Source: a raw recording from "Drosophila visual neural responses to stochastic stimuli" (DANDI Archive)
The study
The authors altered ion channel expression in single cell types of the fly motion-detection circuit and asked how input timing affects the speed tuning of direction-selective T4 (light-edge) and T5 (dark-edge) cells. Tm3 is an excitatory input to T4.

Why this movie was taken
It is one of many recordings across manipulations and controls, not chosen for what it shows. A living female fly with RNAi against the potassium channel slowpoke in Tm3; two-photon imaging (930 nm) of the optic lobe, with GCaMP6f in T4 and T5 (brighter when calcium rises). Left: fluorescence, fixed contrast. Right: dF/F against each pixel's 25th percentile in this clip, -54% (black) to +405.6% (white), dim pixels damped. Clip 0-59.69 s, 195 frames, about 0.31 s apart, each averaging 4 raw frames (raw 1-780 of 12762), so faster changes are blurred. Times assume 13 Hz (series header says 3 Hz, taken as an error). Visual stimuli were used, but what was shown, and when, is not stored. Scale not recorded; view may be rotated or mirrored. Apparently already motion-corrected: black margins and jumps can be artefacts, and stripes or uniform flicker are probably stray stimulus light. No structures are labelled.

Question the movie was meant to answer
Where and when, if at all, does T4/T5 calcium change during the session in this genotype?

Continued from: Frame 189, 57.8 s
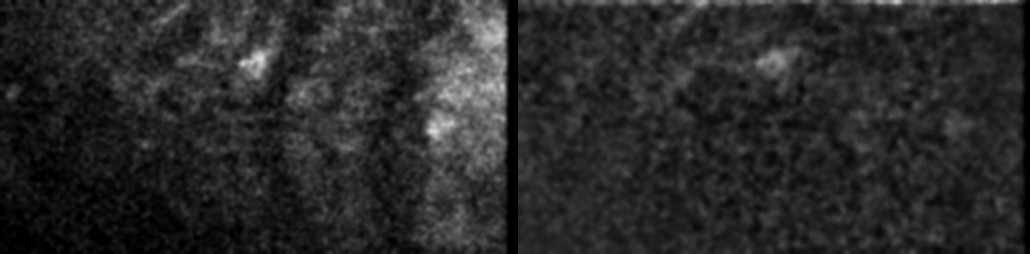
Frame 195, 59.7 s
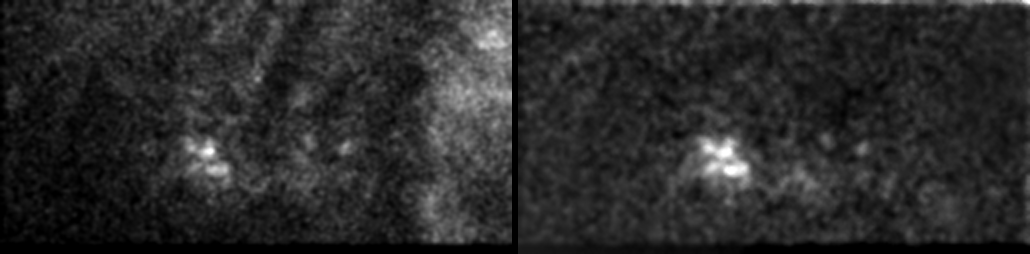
The T4/T5 arbor repeats the sequence it showed near 8 to 11 s. The compact cluster across the narrow gap opens into a loop at 58.2 s as thin neurites in the far corner become active, then shrinks to a V-shaped process, at the site that peaked near 9.8 s. Meanwhile calcium enters the dim neuropil at the lower edge at 58.8 s, strengthens at 59.1 s and advances to a strong four-lobed cluster by 59.7 s. The V stays in place until 59.4 s, so sideways drift cannot explain the advance; its loss by 59.7 s may include a depth change. Small central-strip foci join at the end.

This bout matches the first more closely than any other. The whole pattern returns after about 48 s, with a looser, partial return after 24 s. With brightening and darkening bouts alternating, one 48 s cycle would hold two of each, perhaps light and dark edges moving in different directions. Stimulus-driven recruitment of retinotopic terminals is now the best explanation, with T4 the likelier source in this brightening bout. The recurring lobes favour several terminals over chance motion smear. The broad zone stays nearly flat, and without a control no effect of slowpoke loss can be judged.

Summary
T4 and T5 neurons compare differently timed inputs from neighbouring points in space and send direction-selective signals to the lobula plate. Tm3 probably excites T4 (PMC5435463), so slowpoke loss there could alter T4's input. GCaMP6f reports the resulting T4/T5 calcium, not Tm3's own activity.

The arbor alternated between near-baseline quiet and bouts beginning near 8, 19, 32, 43.5 and 56 s. In the first, activity twice moved away from the lower edge, in the strip and across the narrow gap and then in the dim neuropil, with a four-lobed cluster at 11.4 s. The second began at scattered sites and ended with an advance through the dim neuropil (23.1 to 24.3 s). The third advanced from 31.7 s, turned back toward the lower edge by 34.8 s and ended with a brief burst at 36.3 s. The fourth ran to that edge between 43.7 and 47.4 s. The fifth resembled the first. Successive recruitment of retinotopic terminals by moving stimuli probably explains this, although focus changes altered some shapes.

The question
The movie largely answers this. T4/T5 calcium clearly changes in this genotype, in small neurites of the central strip, across the narrow gap and in the dim neuropil. The two-sided activity at 33.2 s and the four-lobed cluster at 59.7 s show it best, against the near-baseline arbor at 42.2 s. The broad zone is dense in resting signal but also responds: its edge patch near 12 and 36 s, and diffusely by about a third at 33.2 to 34.2 s after allowing for stray light.

Stimulus drive is likely. An even background rises at about 8 to 12, 32 to 36 and from 55 s, and falls at about 20 to 25 and 44 to 49 s, as stray light from a brightening and darkening screen would. The same background course, with bouts at similar times, appears in a fly labelled as a Mi4-driver control and in other flies of the dataset. Bouts during brightening favour T4 and those during darkening T5, but the cells cannot be separated here. Layers are unconfirmed and the directions shown are unknown. The control differs in driver and imaging plane, so no effect of slowpoke loss can be judged. The clip covers only the recording's first 780 raw frames.

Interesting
1. Bouts recur every 11 to 13 s, and the exact pattern returns after about 48 s, with a partial return after 24 s. This fits a cycle of two brightening and two darkening stimuli, perhaps edges in different directions. Confidence is high for a repeating stimulus and low for its identity; times rest on 13 Hz. The remaining frames, the stimulus log and a recording in darkness would test it.

2. Activity moves away from the lower edge in the first and fifth bouts, toward it in the fourth, and reverses on both sides of the narrow gap within the third. Terminals with different preferred directions might be recruited in turn. Confidence is moderate, because focal depth may change. Volumetric imaging with a calcium-insensitive red marker and edges of known direction would test it.

3. A central-strip loop holds about half of its peak rise until 48.3 s, whereas strong foci near the lower edge vanish within about 0.6 s of 34.8 s. The background was still falling during the plateau, so continuing input is likelier than slow clearance. Confidence is low. Decay times over repeated trials, in knockdown and matched control flies, would show whether it is reproducible and linked to slowpoke.

